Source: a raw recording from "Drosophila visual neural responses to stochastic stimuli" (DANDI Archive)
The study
The authors image neurons of the motion-detection circuit in the optic lobe of living fruit flies during visual stimulation, and alter ion channel expression in single cell types to ask how the timing of the inputs to direction-selective cells affects the speed tuning of motion detection. Mi1 is an excitatory medulla input to T4, the cell type selective for moving light edges.

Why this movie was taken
It is one of many recordings made to measure visual responses of Mi1 in control and manipulated flies. This female is a control (Mi1_GC6f) with no manipulation listed. Mi1 carries GCaMP6f, brighter when calcium rises. One panel: two-photon fluorescence (930 nm excitation). The clip is an excerpt, raw frames 4109-4888 of 10105, 4 averaged per frame, about 0.31 s apart, 0 to 59.69 s, using the stated 13 Hz (the series header says 3 Hz, taken as an error). Averaging hides faster changes. The stimulus during this clip is not stored. Stored frames appear already motion-corrected, which can leave black margins and jumps; 1 px smoothing, fixed contrast, no bleaching correction. Uniform flicker or horizontal stripes are probably stray stimulus light. Scale not recorded; the picture may be rotated or mirrored.

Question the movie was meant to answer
Does Mi1 calcium fluorescence change over time in a control fly during a visual-stimulus session, and if so where and how fast?

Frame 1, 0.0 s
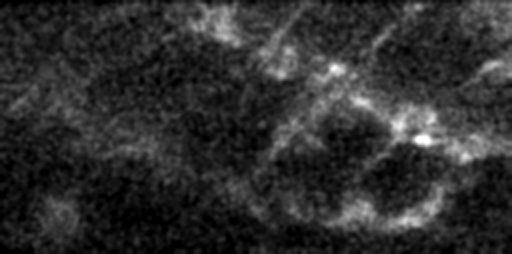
Mi1 neurons repeat once per column across the fly's medulla, each sending a thin main neurite through the layers and branching into arbors at set depths, known from other work as M1, M5 and M9/10. L1 inhibits Mi1 through glutamate. Light makes photoreceptors hyperpolarize L1, L1 releases less glutamate, and Mi1 depolarizes, although GABA receptors also help shape this ON response [PMC6845231]. Calcium then enters and Mi1 terminals release acetylcholine onto T4 dendrites in M10 [PMC5435463]. T4 compares this input with differently timed neighbouring inputs to detect moving light edges, so Mi1's response speed matters for motion tuning. The recording asks when and where Mi1 calcium changes in an unmanipulated fly.

Here the Mi1 arbors form a beaded band with a second, curved band below it, and thin oblique neurites run toward or between them, as expected for layered columnar cells. The darker spaces probably hold unlabelled neurons and glia. Which band is which medulla layer cannot be told from this frame.

GCaMP6f is brightest in the varicosities, above all one compact swelling in the upper band, while the arbors on the opposite side are dim. That swelling could hold high calcium, but denser membrane, more indicator or better focus would look the same. This frame therefore gives only a starting level; activity must be judged from change within each arbor.

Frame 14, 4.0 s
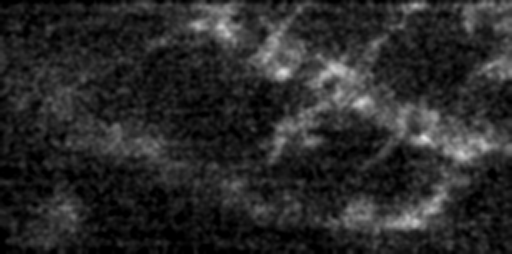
The recording probably opens on the tail of a calcium response in one Mi1 column. The ring-like arbor in the upper band, including its compact swelling, starts bright and loses about a quarter of its GCaMP6f signal by 1.5 s, then settles near a steady level by about 2.5 s. A lower-band arbor, the one next to that band's brighter end, dims over the same time. Most other arbors keep roughly their starting level and the opposite side stays dim. Because each Mi1 samples one point in visual space, a full-field brightening should raise many columns together, which is not seen here.

A smooth decline in arbors at two depths is what calcium clearance after a depolarization would produce, since the nearby unlabelled tissue does not darken with them. The swelling is less steady than the rest of the ring: it dips at 1.2 s, returns by 1.8 s and is weaker again by 4.0 s. The ring also changes shape, and the thin neurite beside it fades and reappears, which suggests slight brain movement through the focal plane, so part of the decline could be loss of focus. The onset lies before the clip and cannot be timed.

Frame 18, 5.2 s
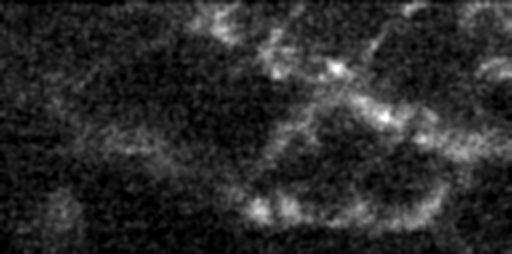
A few Mi1 columns now appear to take up calcium while most stay at their starting level. Between 4.9 and 5.2 s, GCaMP6f brightens abruptly in two adjacent arbors of the lower band, which had been barely above background, and in a short stretch of the upper band. The oblique process between the bands, the far end of the lower band and the dim opposite side do not rise with them.

A brightening in a small patch of visual space could do this: less glutamate from L1 in those columns would let their Mi1 cells depolarize and open calcium channels. Because one Mi1 has arbors at several depths, the paired rise could come from the same cells, though no neurite can be traced between the spots. The rise takes no more than about one averaged frame, within GCaMP6f's reach.

Focus is still shifting, since a thin neurite beneath the upper band fades and reappears, but movement alone less easily explains separated arbors brightening together. Whether the signal persists and decays will test this.

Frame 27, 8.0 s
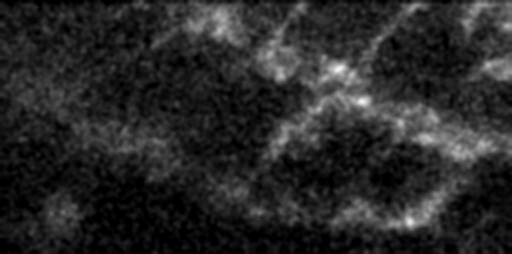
The Mi1 cells that took up calcium now clear it, which makes a local calcium transient the better reading of the earlier brightening. The two adjacent lower-band arbors and the upper-band stretch stay high together through 5.5 s, weaken by 6.2 s, and approach their earlier levels by about 7 s. This abrupt rise and slower fall, shared by separated arbors while the oblique process persists, is hard to explain by focus drift alone.

A third lower-band arbor brightens at 5.5 s, one frame after its neighbours, then falls back more gradually. A bright feature reaching neighbouring columns in turn could cause this delay, but so could unequal responses or slight movement.

As L1 inhibition returns, Mi1 probably repolarizes, its calcium channels close, and pumps and exchangers remove calcium. The roughly one-second decline is slower than GCaMP6f's usual decay after brief activity, so calcium entry may have continued or clearance been slow. It therefore does not measure Mi1's voltage speed.

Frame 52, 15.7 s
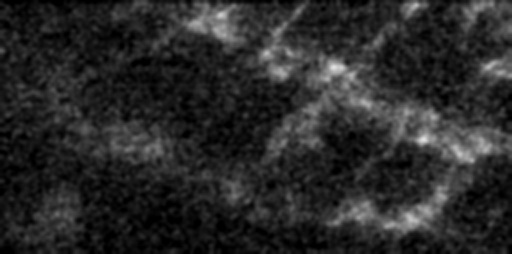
Single Mi1 arbors take up calcium briefly in two places while the rest stay near their resting level. At 8.9 s the lower-band arbor that followed the pair near 5 s brightens by about two thirds within one averaged frame, stays up at 9.2 s and is back near rest by 9.5 s. The pair, the brighter end of its own band and the upper band do not rise with it. This suits a short release from L1 inhibition in one column, so the earlier following response was not the only one that arbor makes. At 12.3 s a small spot at the edge of the dim opposite side emerges, peaks at about three times its usual level at 12.6 s and is gone by 13.5 s; a local calcium rise there is possible, although a process crossing the focal plane would look similar.

The shared rise of the pair and the upper-band stretch does not recur in these 8 s. The compact swelling varies only slightly.

A thin neurite running from a forked arbor in the upper band toward the lower band also comes and goes: it is visible at 9.2 s, sharpest at 10.5 s, almost lost at 13.2 s and back at 15.7 s. Its course fits a Mi1 main neurite linking two layers. Because the arbor's outline changes with it and the lower band does not brighten in step, the neurite is probably moving through focus rather than carrying a calcium signal.

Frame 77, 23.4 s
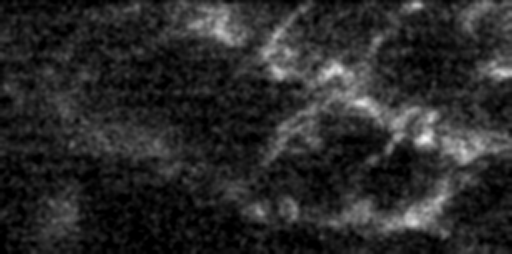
The lower-band Mi1 arbor that brightened at 8.9 s probably takes up calcium again at 17.2 s, while the other arbors hold near rest. Its GCaMP6f rises by about two thirds in one averaged frame, is weaker at 17.5 and 17.8 s and is back near rest by 18.2 s. The field as a whole is slightly brighter at that moment, but the brighter end of the same band does not gain, so stray light alone does not explain it. A repeated brief release from L1 inhibition in this column would fit; so would spontaneous depolarization.

At 23.4 s the pair that responded near 5 s sharpens into two distinct spots, but this is not a clear second response. The two arbors gain only roughly half their level, far less than the threefold rise seen before, they had been creeping up since about 21 s, and the upper-band stretch that rose with them earlier does not jump. The thin neurite below the forked arbor turns beaded at the same moment and the upper-band branches sharpen, so a shift in focus is the likelier cause, though a small calcium rise cannot be excluded.

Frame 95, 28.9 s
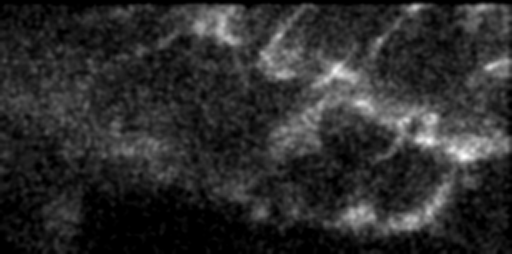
The neighbouring lower-band Mi1 arbor is the active one here, probably taking up calcium twice in quick succession. It brightens by about a third at 26.2 s, eases off by 27.1 s, then reaches about one and a half times its earlier level at 27.4 s within one averaged frame and falls again over about half a second. The brighter end of the band does not follow it. Two weak, closely spaced depolarizations of one column could produce this. The evidence is weaker than at 8.9 and 17.2 s, because an upper-band stretch on the far side of the ring flickers up at 27.4 s too and a faint process toward the dim side is clearest at 27.1 s, both consistent with tissue movement.

The pair that sharpened at 23.4 s shows no clean decay. It loses a little by 24.3 s, then wavers around a slightly raised level until 28.6 s. Its earlier calcium transient fell smoothly to rest over about two seconds, so this irregular course favours focus over calcium for that appearance. When the thin neurite reappears at 28.9 s, only one faint spot accompanies it where the pair was. No rise is shared across many columns.

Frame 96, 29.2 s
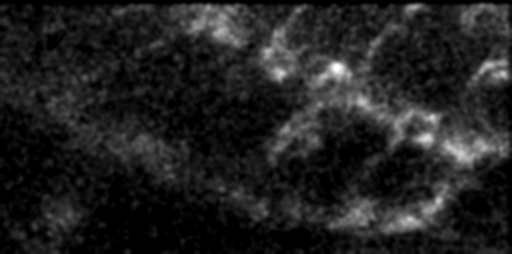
The Mi1 arbors show no convincing calcium response in this single 0.3 s step. What changes is probably which part of each arbor lies in the focal plane. The thin neurite below the forked arbor loses most of its length, leaving a short stub, while the arbor itself opens into a partial ring. At the same moment a cross-shaped arbor in the upper band becomes a compact bright spot, and an arbor at the edge of the field changes from a short bar to an arch. Calcium entry should brighten a neurite or terminal without redrawing its outline, so simultaneous shape changes across several columns point to slight tissue movement.

A calcium rise in the compact spot cannot be excluded, but the change in its shape makes its brightness unreliable. The lower-band arbors stay near their previous level, and the pair that stood out at 23.4 s stays faint even as the neurite fades, so there is no sign of a new shared depolarization.

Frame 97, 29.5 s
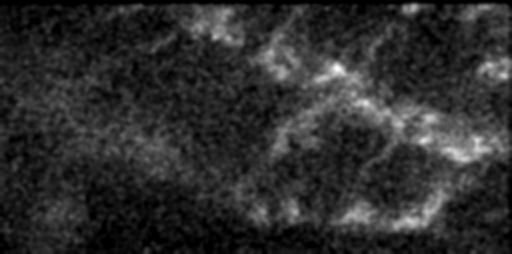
The same pair of lower-band Mi1 arbors stands out again, but here the tissue has probably moved back through the focal plane, so renewed calcium entry is not established. Within one 0.3 s step the two arbors become distinct spots, and the thin neurite below the forked arbor regains its length. The forked arbor loses its partial ring, the arch at the edge of the field becomes a compact patch, and the bright upper-band spot dims slightly and spreads along a short branch. Outline changes across several columns are not what calcium binding to GCaMP6f would produce, and the field as a whole is brighter too.

At 23.4 s the pair and the neurite also appeared together, so focus probably dominated both moments. A weak local depolarization coinciding with movement remains possible. The brighter end of the lower band and the dim opposite side stay near their previous levels, so there is no shared response across columns.

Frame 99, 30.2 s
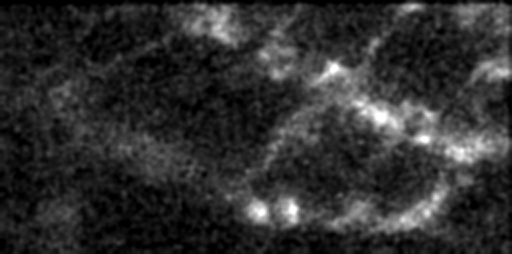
The same pair of lower-band Mi1 arbors now very probably takes up calcium, in a clear repeat of the transient near 5 s. The pair stays weak through 29.8 s, then GCaMP6f jumps in both arbors within one averaged frame, together with a short stretch of the upper band. The neighbouring lower-band arbor does not rise, and the dim opposite side shows no comparable increase, so the response is confined to a few columns.

Focus still shifts: the arch at the edge of the field returns and an oblique neurite sharpens. But the thin neurite below the forked arbor fades while the pair brightens, separating two signals that I had found coupled at 23.4 and 29.5 s. Movement may add to the rise but poorly explains this pattern.

Release from L1 inhibition in the same columns could depolarize these Mi1 cells again. The roughly 25 s gap would suit a repeating stimulus, but two events cannot establish a period.

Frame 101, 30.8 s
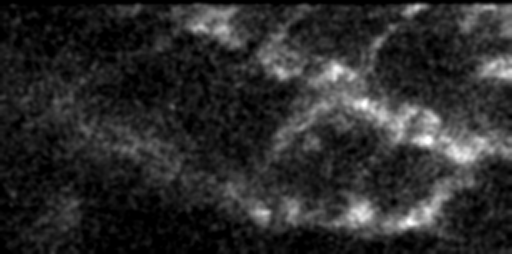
The Mi1 response is spreading beyond the pair that began it. GCaMP6f in the pair drops clearly by 30.5 s and is weaker still at 30.8 s, and the upper-band stretch that rose with it also dims. Meanwhile the neighbouring lower-band arbor strengthens at 30.5 s and nearly doubles its resting level by 30.8 s. The ring-like arbor, the upper-band stretch beyond it and the arch at the edge of the field have also climbed by roughly two fifths or more above rest, while the dim opposite side has not changed.

The order from pair to neighbour echoes that near 5 s, although the lag is now about 0.6 s rather than 0.3 s and more columns join in. A bright feature crossing adjacent points in visual space could release these columns from L1 inhibition in turn. The arch closes into a patch and the oblique process loses its lower end, so movement contributes, but changes of focus do not easily raise so many arbors on one side together. The pair's first fall is slightly faster than near 5 s, which would suit briefer calcium entry followed by pumps and exchangers clearing the rest. Because the neighbouring arbor also brightens by itself, a travelling response remains a guess.

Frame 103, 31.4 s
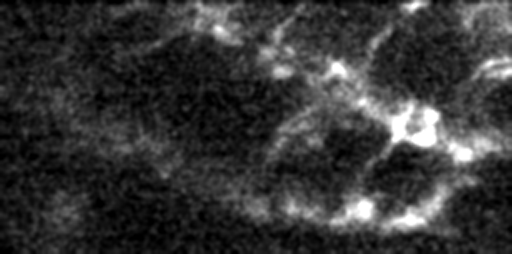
A calcium response now sweeps through many Mi1 columns on this side of the tissue, strongest in one of them. The ring-like arbor in the upper band shows two bright spots at 31.1 s, and by 31.4 s GCaMP6f floods almost its whole outline and saturates the display, so its peak cannot be read. In the same step the neighbouring lower-band arbor reaches more than two and a half times its resting level, and the brighter end of the lower band, the upper-band stretch beyond the ring and the arch at the field edge reach nearly twice theirs. The unlabelled tissue between them and the dim opposite side do not brighten, so stray light is not the cause. The pair that led at 30.2 s is not at a peak.

Many columns rising within one averaged frame is what a larger brightening would do by releasing them all from L1 inhibition. A change in the fly's state could also do it. A thin neurite appears beneath the ring, running toward the lower arbor, so these could be one cell at two depths, but with so many arbors rising together their timing alone does not show it, and the neurite cannot be followed all the way. Focus shifts too, as the arch reopens and several processes sharpen, but less easily explains rises this large in arbors whose outlines persist.

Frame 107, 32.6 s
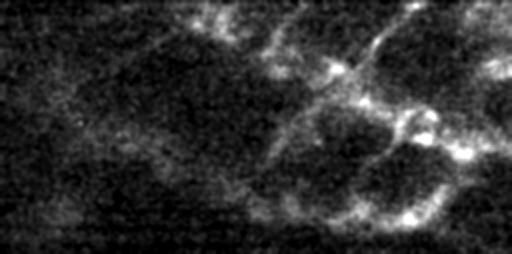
The regional Mi1 response now splits into arbors that clear calcium and arbors that hold it, and the pair fires again. At 31.7 s both lower-band arbors of the pair jump back to roughly three to four times rest, together with the same upper-band stretch that accompanied them near 5 s and at 30.2 s, then fall within one or two averaged frames. This third coupled rise supports the idea that these arbors are two depths of the same columns, and it comes one frame after the ring's peak.

The ring-like arbor falls steeply, to a little over half its rise by 32.6 s, leaving an open outline with one swelling still saturated. The lower-band arbor beneath it falls further over the same interval. By contrast the brighter end of the lower band, the upper-band stretch beyond the ring and the arch at the field edge stay within about a fifth of their highest rise. The upper part of the connecting neurite stays visible, so the arbors have not simply left focus.

In other work a 5 s light step gives Mi1 a transient that decays within 2 s to a plateau [PMC6845231], so a lasting brightening seen by many columns could produce both the peak and the hold. No stimulus record confirms it. The falls reflect calcium clearance and the indicator as well as voltage.

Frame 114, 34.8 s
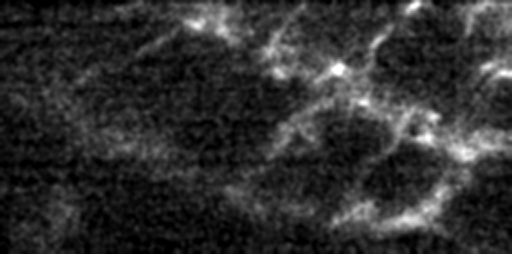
Many Mi1 arbors on this side hold a raised calcium level for about 2 s and then begin to let it go together. From 32.6 to 34.2 s the brighter end of the lower band, the upper-band stretch beyond the ring and the arch at the field edge stay at roughly one and a half to two times rest. By 34.8 s all of them have stepped down, to roughly half of their rise or less. The ring-like arbor and the lower-band arbor beneath it hold about half of their peak rise to 33.8 s and then fall too. The opposite side stays dim throughout, so the response has a spatial limit.

A plateau ending nearly at once in many columns is what a lasting brightening would leave when it stops and L1 inhibition returns, with pumps and exchangers then clearing the calcium. A shift in the fly's arousal or a slow movement of the tissue are alternatives. The neurite beneath the ring fades at 34.2 and 34.5 s, showing that focus wavers, but it is sharp again at 34.8 s while the ring is dimmer than at 32.6 s, so loss of focus alone does not explain the decline.

The pair and its upper-band stretch had a briefer rise: the pair is back near rest by about 33.5 s. A compact upper-band spot farther away stays bright, so the fall is not general bleaching.

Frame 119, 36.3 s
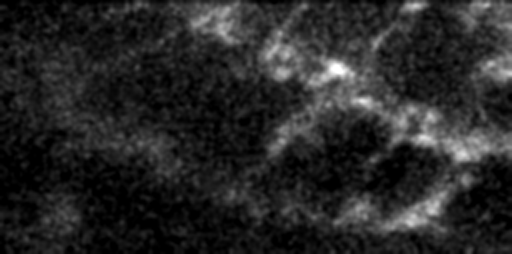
The regional Mi1 response continues to die away, with no new depolarization shared between layers. By 36.3 s the ring-like arbor, its basal swelling and the upper-band stretch beyond it retain roughly a tenth to a fifth of their peak rise, and the neighbouring lower-band arbor is back at rest. The brighter end of the lower band and the arch at the field edge retain somewhat more. The swelling still looks brightest, but that reflects its higher starting level: relative to its own rise it falls in step with the rest of the ring, so there is no sign that calcium is cleared more slowly there. Calcium channels have probably closed in most of these columns, with pumps and exchangers completing the return.

Focus is the likelier cause of the remaining changes. The neurite beneath the ring shrinks to a faint remnant from 35.4 s, and the ring opens and closes. The upper-band stretch beside it sharpens at 35.1 s, then softens. The compact upper-band spot does not share the decline and stays bright, while the arbors on the opposite side stay dim.

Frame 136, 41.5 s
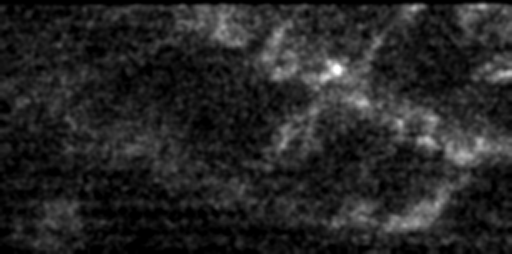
The last of the regional Mi1 calcium signal fades by about 38 s, and no new depolarization shared between layers follows. The arch at the field edge and the brighter end of the lower band reach their earlier resting level between about 37 and 38 s. The swelling at the base of the ring-like arbor is slightly brighter from 38.8 to 39.7 s, then weaker from 40.6 s. The lower-band arbors do not rise with it, and the arbor rounds into a closed ring at that time and breaks up by 41.5 s, so movement through focus probably explains this.

The compact upper-band spot behaves differently. It rose modestly with the regional response and is still about a quarter above its earlier level while the ring has returned to rest. That terminal may hold calcium longer, or the tissue may have settled with it in better focus.

By 41.5 s most other arbors are somewhat dimmer than early in the recording, while the nearby unlabelled tissue is about as bright as before, so less stray light does not account for it. Bleaching, a slow drift in focus or calcium falling slightly below rest could each produce this, and the movie cannot separate them.

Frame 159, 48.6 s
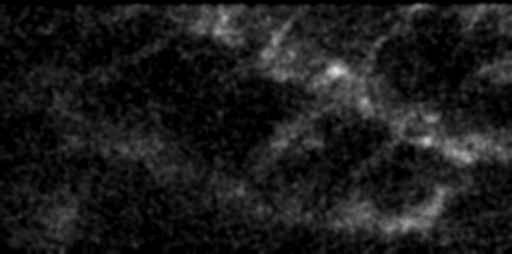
The Mi1 arbors remain near rest over these 7 s, with no calcium rise shared between layers or across columns. The lower band keeps its level and the opposite side stays dim, so nothing here suggests that L1 inhibition lifted over many points in visual space.

The compact upper-band spot stays near saturation through 44.0 s, varies in shape, and is clearly weaker at 48.6 s. Stray light fell too, but the background was about as dark at 46.2 s, when the spot was brighter, so some of the loss is local. Calcium may be slowly cleared from that terminal, or it may be leaving focus, which its changing outline suggests.

Focus probably also explains the forked arbor, whose branches are sharp at 42.8 s and blurred by 44.0 s. The neurite beneath the ring-like arbor becomes faintly visible again from 46.2 s without a lasting rise in the ring or lower band, so it does not mark a new depolarization. Brief transients between the moments checked could have been missed.

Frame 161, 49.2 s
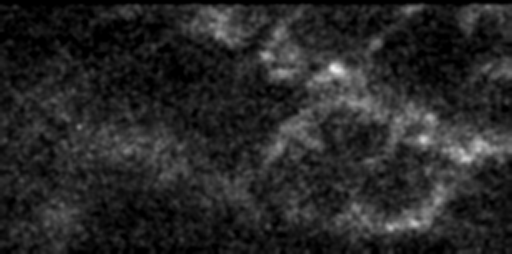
The Mi1 arbors show no convincing depolarization over this 0.6 s; slight tissue movement explains most of what changes. The oblique process between the bands becomes more continuous and appears to join the upper band, while the upper-band stretch next to it changes from a separate spot into a smooth strand. The neighbouring branched arbor is redrawn at the same time. Calcium binding to GCaMP6f would brighten these branches without moving their outlines.

The compact upper-band spot brightens at 48.9 s and tightens by 49.2 s. This partial recovery makes steady calcium clearance, which I offered for its dimming at 48.6 s, less likely than focus, although a small calcium rise in that one terminal remains possible. The lower band gains nothing clear in step, and the faint lift on the dim side also affects the background, so it does not indicate wider release from L1 inhibition.

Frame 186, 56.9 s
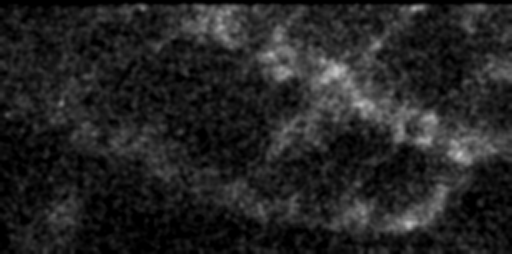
One Mi1 arbor in the lower band, the same neighbour of that band's brighter end that had acted alone before, takes up calcium briefly. It is diffuse at 49.2 s and only slightly raised at 50.2 s, then reaches about twice its recent level at 50.5 s within one averaged frame. It holds there at 50.8 s, drops by 51.1 s and is back to a faint patch by about 52.3 s. A release from L1 inhibition lasting well under a second in one column, followed by calcium clearance, could produce this. Its neighbour along the band changes little at the peak, the pair is silent and the opposite side stays dim, so the response is local.

The upper band does not confirm it: the ring-like arbor does not rise with it, and sharpens only at 51.7 s, when the lower arbor is already fading. The upper arbor of this cell may lie outside the focal plane. The neurite beneath the ring disappears at 51.7 s and is clearest at 54.5 s without a calcium rise at either level, so focus still shifts, but it less easily explains so abrupt a rise and fall in one arbor. The compact upper-band spot stays fairly bright to 54.5 s, then weakens and spreads, ambiguous between calcium and focus. No other arbor responds before 56.9 s.

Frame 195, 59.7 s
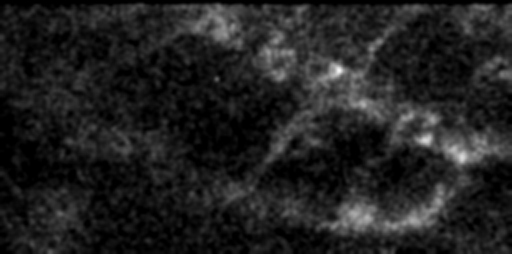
The same lower-band Mi1 arbor, next to that band's brighter end, takes up calcium once more as the clip ends. It stays faint and uneven through 59.1 s, more than doubles its GCaMP6f signal at 59.4 s within one averaged frame, and has already lost about two fifths of that rise by 59.7 s. The rise and the start of its decay match the transient at 50.5 s. The brighter end of the band and the ring-like arbor do not jump with it, so one column was probably released from L1 inhibition, or depolarized by itself.

Movement through focus continues: the oblique process becomes continuous almost to the lower band, and the neurite beneath the ring is sharp at 58.5 s and nearly gone by 59.7 s. It does not easily account for so large and local a change.

Over the minute, Mi1 calcium did change in this control. Most events were brief rises within about 0.3 s in one or a few columns, falling over roughly half a second to two seconds. One event, from about 30 to 37 s, involved nearly all arbors on one side of the tissue and held for several seconds. Without the stimulus record, none can be tied to light.

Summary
Each Mi1 neuron serves one column of the fly's medulla, with arbors at several depths. From other work, light makes L1 release less glutamate, Mi1 depolarizes with help from GABA-dependent inputs [PMC6845231], and calcium entry drives acetylcholine release onto T4. Here Mi1 calcium changed on two scales. Single columns or small groups had brief transients: a lower-band pair and an upper-band stretch rose together at 5.2, 30.2 and 31.7 s, and a neighbouring lower-band arbor rose apart from the pair at 8.9, 17.2, 50.5 and 59.4 s, and less clearly at 26.2 and 27.4 s. From 30 s a regional response built up: the pair led, the neighbour followed at 30.8 s, the ring-like upper arbor saturated the display at 31.4 s, and nearly all arbors on that side were raised by about two thirds from 32 to 33.5 s. They fell together after about 34.2 s and reached rest between about 35 and 38 s, while the dim opposite side did not change. The clip probably opens on the tail of an earlier response in the ring. The pair's appearances at 23.4 and 29.5 s are better explained by focus.

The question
Yes, with limits. Mi1 calcium changes in this control, in single columns and, once, across much of one side of the field. Onsets of the brief events take one averaged frame, about 0.3 s or less. The pair rises to three to four times rest or more and loses half of that in about 0.3 to 1.3 s; the neighbouring arbor's rises last about half a second to one second. The regional response climbs over about 1.5 s, holds for about 3 s and decays over one to three more. The unlabelled tissue did not follow these changes, so stray light is not the cause. These times include GCaMP6f kinetics and averaging, so they do not give Mi1's voltage speed. Tissue movement leaves weaker events ambiguous, and from about 40 s most arbors are dimmer for reasons the movie cannot separate. Without the stimulus record, no event can be called a visual response.

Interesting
1. The lower-band pair and one upper-band stretch rose together three times and never clearly apart, which suggests arbors of the same columns at two depths. The neighbouring arbor followed by 0.3 s at 5 s and 0.6 s at 30 s. This could be a feature crossing adjacent columns, or spontaneous activity. Confidence is high for the coupling, low for the order. Mapping receptive fields and presenting moving edges, then darkness, at a faster frame rate would test it.

2. The neighbouring arbor was active by itself at least four times, without the pair or the ring. Its column may be driven separately or be more excitable, and its upper arbor may lie out of focus. Confidence is moderate that these are calcium transients, low for the cause. Volumetric imaging with a calcium-insensitive red marker would test both.

3. The response after 30 s combined a sharp peak in some columns with a plateau of about 3 s in many, ending nearly together. In other work a 5 s light step gives Mi1 a transient followed by a plateau [PMC6845231], so a lasting brightening over part of the visual field is one guess; a change in the fly's state is another. Confidence is high for the event, low for its cause. Aligning it to the stimulus and to the fly's movements would decide.

